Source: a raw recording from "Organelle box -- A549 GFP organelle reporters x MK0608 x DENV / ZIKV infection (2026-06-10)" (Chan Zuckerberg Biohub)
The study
Live A549 human lung adenocarcinoma cells carry one GFP organelle marker and one mCherry virus reporter, and are filmed with or without dengue or Zika virus, in MK-0608 (an inhibitor of viral genome replication) or its solvent DMSO.

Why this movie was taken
It is one of 9 fields of well 08, the uninfected, DMSO control; fields of one well may overlap. Nobody chose it for what it shows. Top left: GFP-TOMM20 (mitochondrial outer membrane), a maximum projection that may not span the cells' whole depth. Top right: label-free phase, one plane. Bottom left: mCherry pAL40, a dengue infection sensor; from general knowledge, not the record, such sensors are anchored in the endoplasmic reticulum and move into the nucleus once cut by the viral protease. Bottom right: merge, GFP green, mCherry magenta. Spinning-disk confocal, 0.352 µm per pixel. Only 4 frames, at 0, 6, 12 and 18 h after the first, so cells can move, divide or detach unseen between them. Contrast is fixed, gamma 0.7, and the brightest parts can saturate; bleaching, drift and focus are uncorrected. No nuclear or membrane stain is shown.

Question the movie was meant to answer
Without virus or drug, what do the mitochondria, the sensor signal and the cells look like over 18 h, and does any of it change?

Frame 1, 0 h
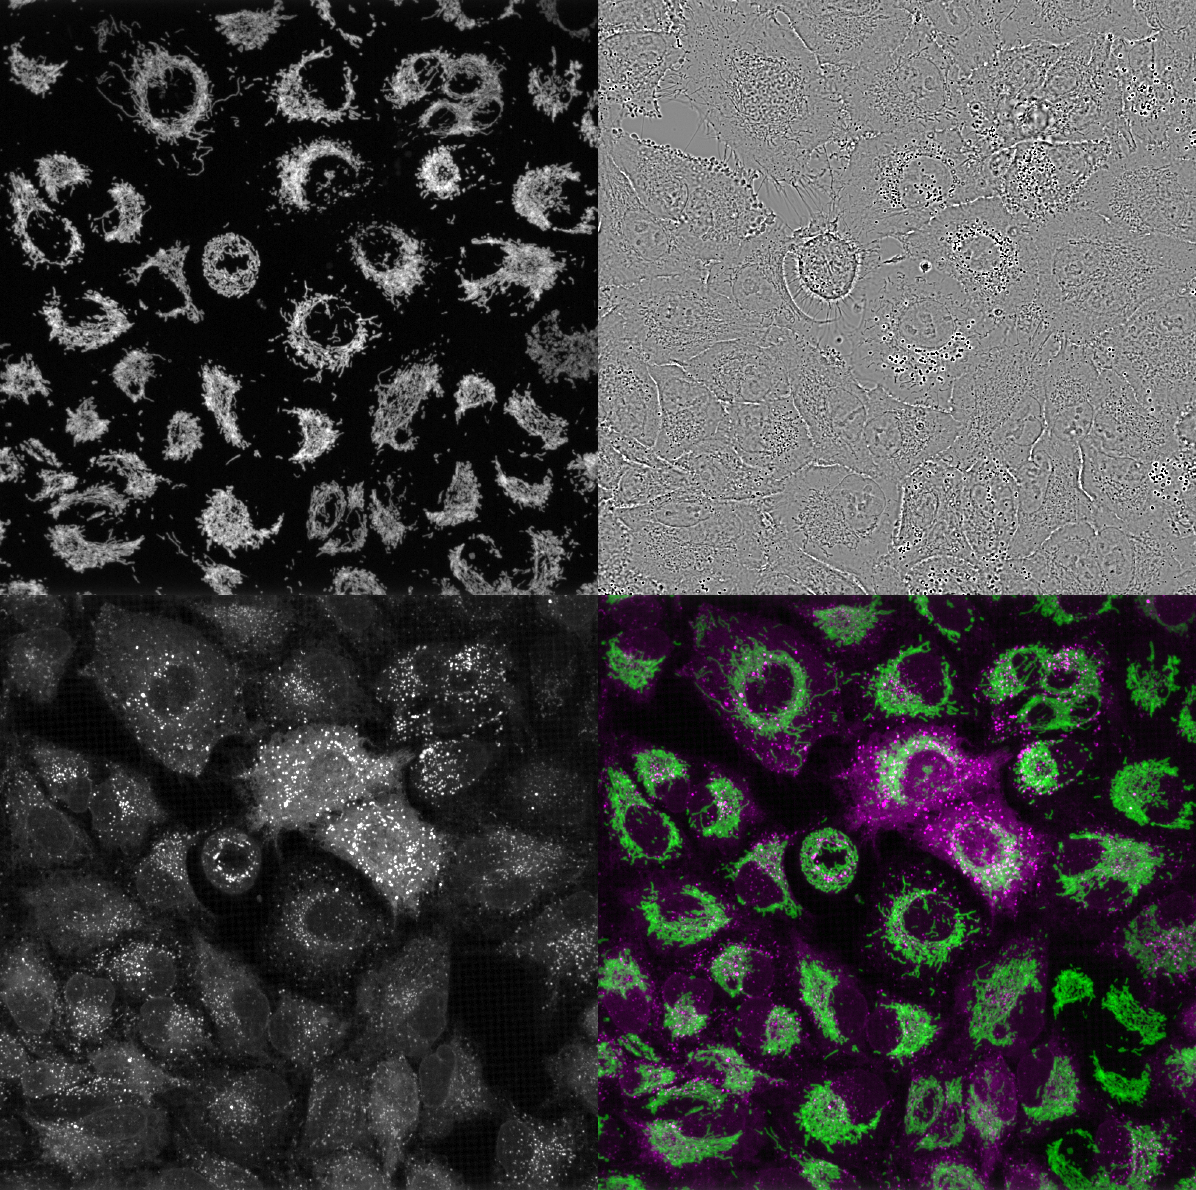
These A549 cells form a nearly confluent epithelial sheet, with a few gaps still open. Their mitochondria make ATP and constantly fuse, divide and travel along microtubules, and TOMM20, part of the outer-membrane protein import machinery, outlines them. The sensor, if ER-anchored as expected, should stay outside the nucleus until a dengue protease cuts it. With no virus or drug here, the well tests how much organelles and sensor vary on their own.

At this point the cells look healthy and mostly in interphase. Their mitochondria form dense threads and short rods that ring or cap the nucleus, with a few longer tubules reaching outward. One cell is probably in mitosis: it has rounded up, retraction fibres still tie it to the substrate, and its mitochondria form a shell around a cleared centre where the spindle and chromosomes would lie, though no DNA stain confirms this.

Sensor level differs greatly between cells: two neighbours express far more than the rest, while several cells at lower right have mitochondria but almost no sensor. Faint rims around some nuclei fit ER anchoring, since the nuclear envelope is continuous with the ER. The many bright puncta are perhaps mCherry accumulating in lysosomes. Without infection, neither brightness nor puncta can be read as viral protease activity.

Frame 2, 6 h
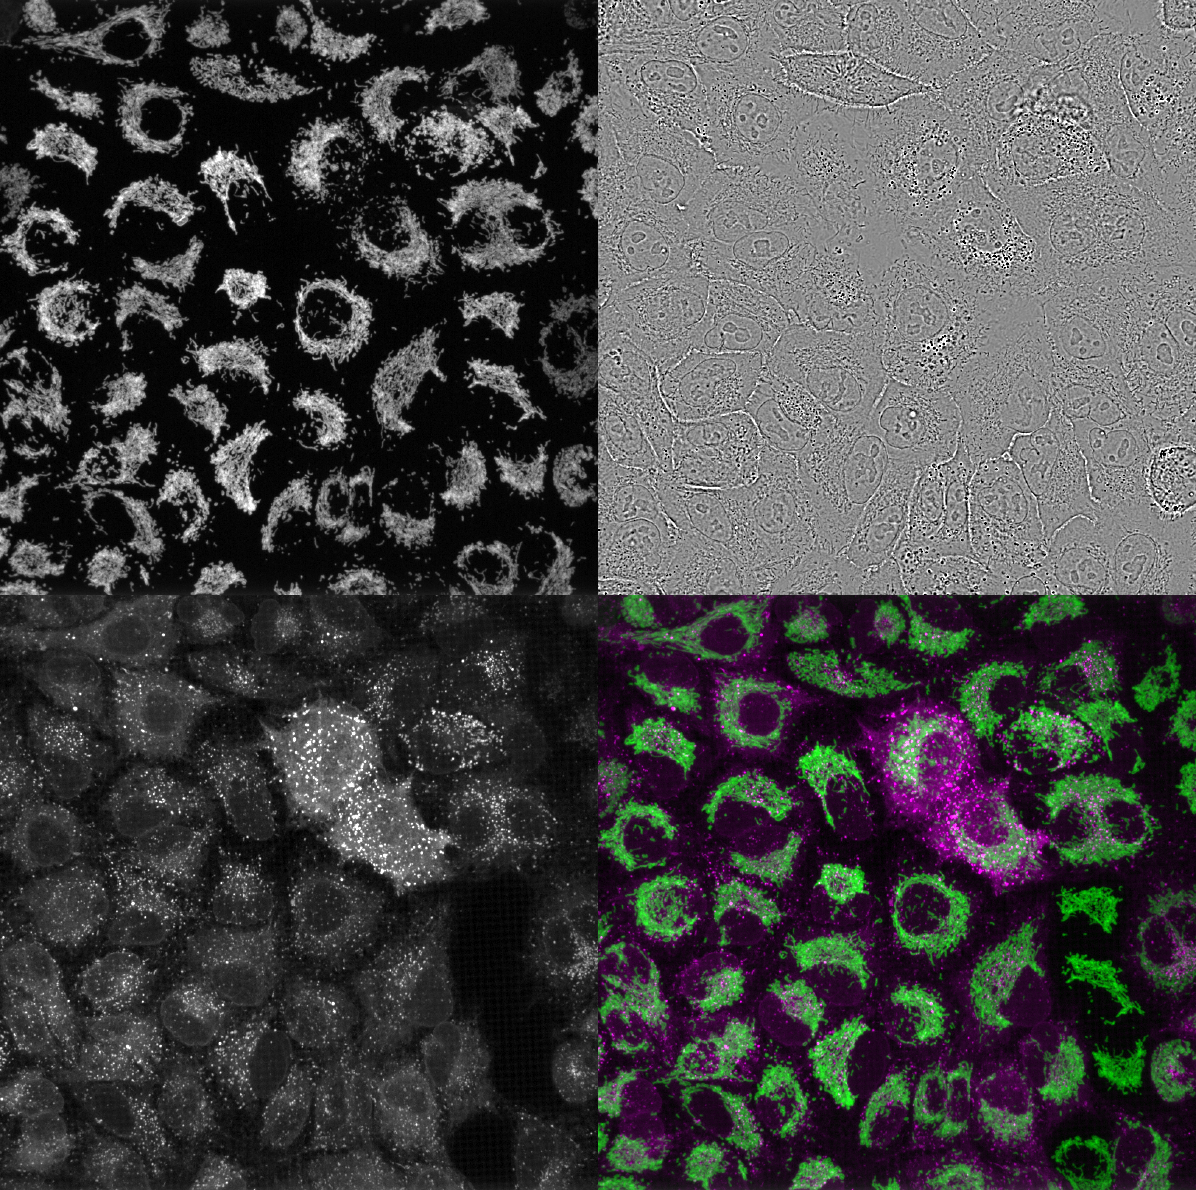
The sheet keeps growing and closing its gaps. The rounded cell has gone from its place, and thin cell margins carrying faint sensor now cover the gap that lay beside it. It probably finished mitosis and its daughters respread, but six hours is too long to identify them, and detachment can't be excluded. Another cell, at the right edge, has now rounded up with its mitochondria drawn around it, probably entering division. Near the top, an elongated cell has drawn in its margin, leaving retraction fibres, and shows evenly scattered short mitochondrial rods and no clear nucleus; it may also be starting to round.

Mitochondria still cap or ring the nuclei. The two most widely spread cells have pulled in the long tubules they sent outward at 0 h, as expected when neighbours take up the space; in the rest of the sheet long tubules are about as common as before, so this is no sheet-wide shift toward fission.

The two strong sensor expressers remain bright; the upper one has become rounder, with nearly the same area. Its signal also lies over the nucleus, as it already did at 0 h, perhaps from ER above or below it, so nuclear overlap alone need not mean viral cleavage. The sensor-poor cells remain dark, suggesting stable differences in expression.

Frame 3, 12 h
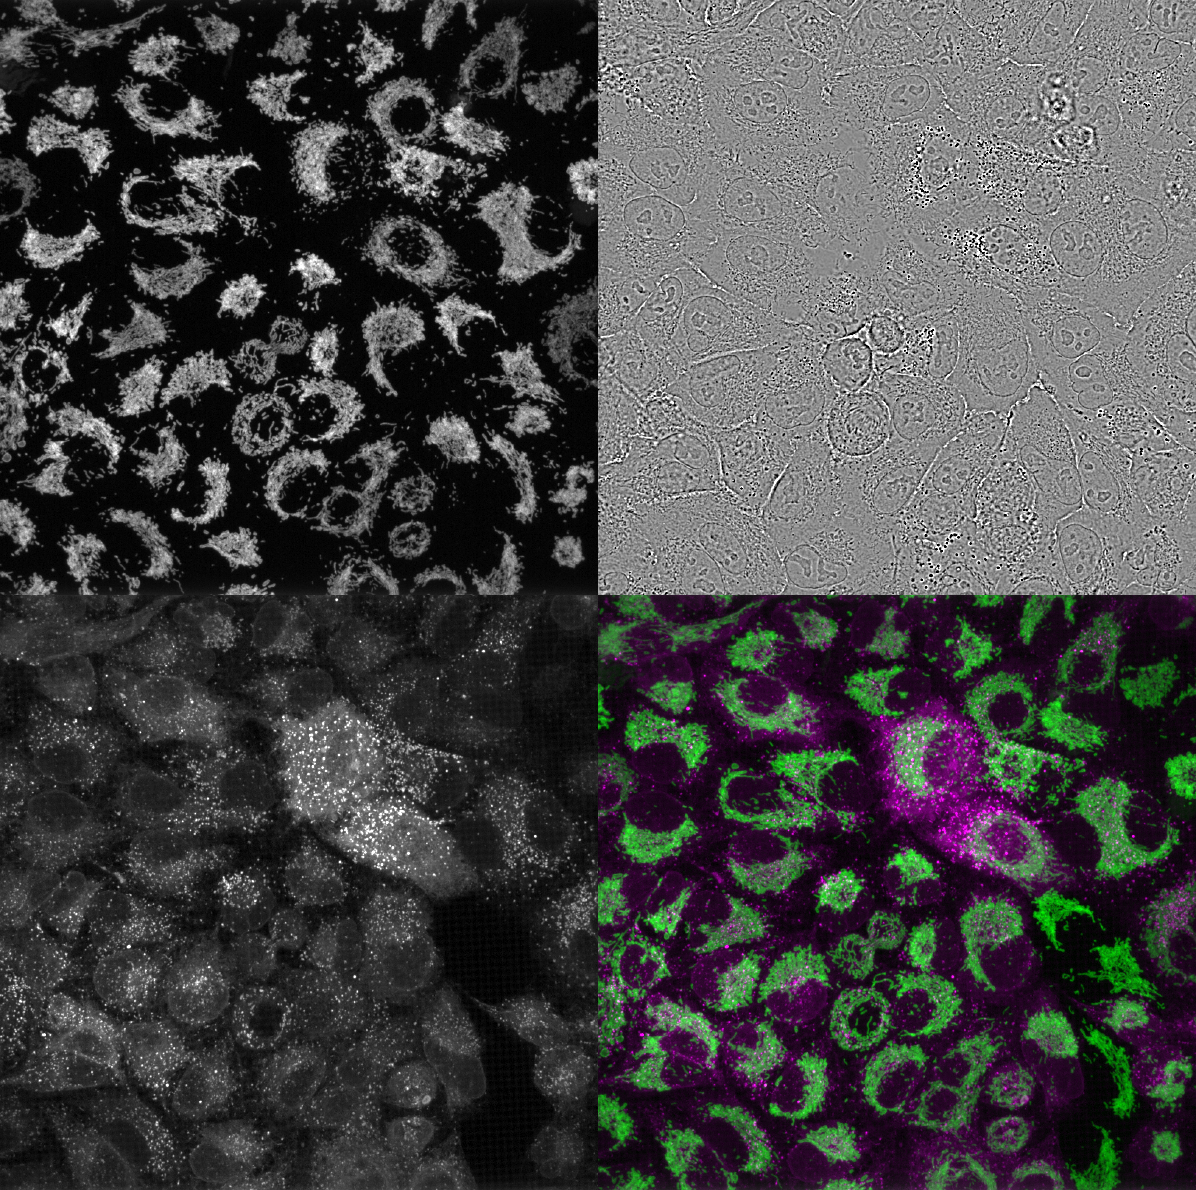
The sheet is proliferating, and this frame catches division at two stages. Near the middle, two small rounded cells pressed together, each with its own mitochondrial network meeting at a narrow waist, are probably sisters in late cytokinesis. Just below them, a larger rounded cell has its mitochondria as short rods in a shell, with only a few threads inside. In other cells, mitotic CDK1 with cyclin B activates the fission protein Drp1, which helps partition mitochondria [PMC10378656]. The sensor also forms a ring around a dark centre in this cell, as it did in the rounded cell at 0 h, which fits membrane anchoring, since ER is largely excluded from the spindle. Two more small, round mitochondrial clusters farther down could be another recent pair. The cell rounded at the right edge at 6 h can no longer be identified; compact sensor-positive cells lie where it was.

Interphase mitochondria remain perinuclear. A few cells hold long tubules, but across the sheet these are no commoner than at 6 h, so the network shows neither a general fission nor a recovery from one.

The strong sensor expressers persist; the lower has become more elongated, and signal still overlies its nucleus. The sensor-poor cells have moved and changed shape yet stay dark, supporting stable expression differences.

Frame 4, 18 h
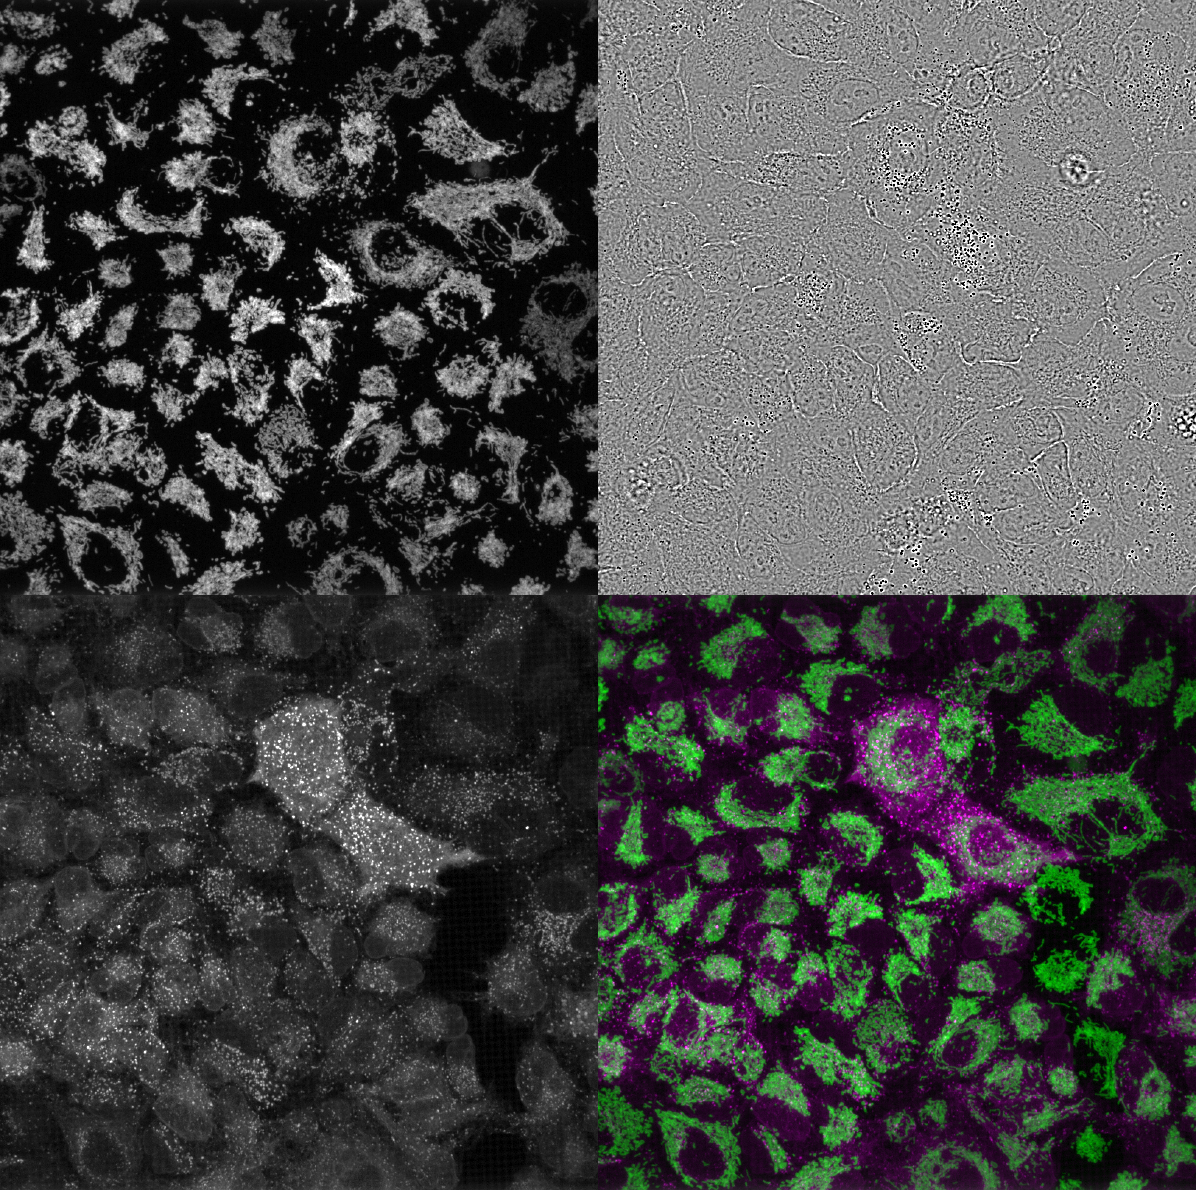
The sheet is now visibly more crowded: many small, compact mitochondrial clusters pack the middle and left, where fewer, larger networks lay at 12 h, and the field holds roughly a fifth more clusters. Proliferation is the likeliest cause, though cells may also have moved in. Division probably continues: near the top, beside the upper strong expresser, two small rounded cells lie side by side with their mitochondrial networks joined at a waist, like the 12 h pair, which can no longer be recognised. Close to where the large rounded cell lay at 12 h, one cell has evenly scattered short rods, a curved outline and no clear nucleus; it could be the same cell or another near mitosis. A granular body with hazy TOMM20 above the sheet may be a dying or detached cell.

Crowding probably leaves each cell less room to spread its mitochondria along microtubules. The large cell to the right keeps an extended network, with long tubules crossing its nuclear region, so compaction varies between cells and needs no sheet-wide fission.

The two strong sensor expressers remain, the lower now stretched to a point. Both are rich in phase-visible granules, perhaps lysosomes or lipid droplets. The sensor-poor cells stay dark, but their territory narrows as sensor-positive neighbours press in and separate the lowest from the rest. Over 18 h, this uninfected field shows growth and rearrangement, with no clear sensor shift into nuclei.

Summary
These A549 cells sustain a growing epithelial sheet while their mitochondria, outlined by TOMM20, change layout with each cell's shape and cell-cycle stage. At 0 h the sheet is nearly confluent and its interphase mitochondria ring or cap the nuclei. One rounded cell, probably mitotic, holds its mitochondria in a shell with the sensor ringing the same cleared centre. By 6 h thin cell margins have closed the gaps, the two most spread cells have pulled in their long tubules, and another cell has rounded at the edge. At 12 h a probable sister pair finishes cytokinesis beside a mitotic-looking cell. By 18 h another sister-like pair is present, the sheet is more crowded and many mitochondrial networks are compact, most likely because proliferation leaves each cell less room to spread. Long tubules stay about as common across the sheet, so there is no sign of general fission. Sensor level differs strongly between cells: two strong expressers and a sensor-poor group keep their character throughout. The puncta may be lysosomal: mCherry freed from its fusion partner can survive and accumulate there [PMC10085801], which is untested here.

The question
The movie answers it largely. Without virus or drug, mitochondria stay mostly perinuclear networks of rods and threads (all frames), form shells in probable mitosis (0 and 12 h), and become more compact with crowding (18 h). The number of mitochondrial clusters rises by roughly half over 18 h, more than in neighbouring fields of the well, so local movement of cells probably adds to division. The sensor stays diffuse and punctate, very uneven between cells, and fills no nucleus. In an infected well of the same experiment it fills many nuclei smoothly from 6 h while the cytoplasm darkens, as an ER-anchored dengue sensor should once cut [PMC9640912]. Signal overlies the nuclei of strong expressers here from 0 h, so overlap alone is a poor sign of infection; smooth filling with a dark cytoplasm is a better one. The brightest puncta fade by about a quarter while mean sensor level does not fall. They fade in neighbouring fields too, so bleaching or turnover could explain it. The six-hour gaps hide divisions and losses, no stain marks nuclei, which phase barely shows at 18 h, and bleaching and focus are uncorrected.

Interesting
1. The sensor-poor cells stay in one neighbourhood with ordinary TOMM20, while a cell at the right edge has dim TOMM20 but visible sensor. The reporters may be lost or silenced independently, perhaps within a clone. The pattern is clear, the cause a guess. Sorting these cells and measuring reporter DNA and mRNA would test it.

2. The upper strong expresser keeps its mitochondria in a crescent on the same side of the nucleus in all four frames, with sparse fragments opposite. A stable centrosome position could maintain this polarity. I am moderately sure it persists; frequent imaging with centrosome and microtubule labels, then nocodazole, would test the mechanism.

3. One network near the right side serves two nuclei: sensor-dark ovals suggest them at 0 h, and phase shows them clearly at 6 and 12 h with no cell border between. A binucleate cell now seems likelier than separating sisters, since the pair shares its mitochondria for 12 h. Only one nucleus is clear at 18 h, so confidence is moderate; DNA and membrane dyes with imaging every 10 minutes would decide.

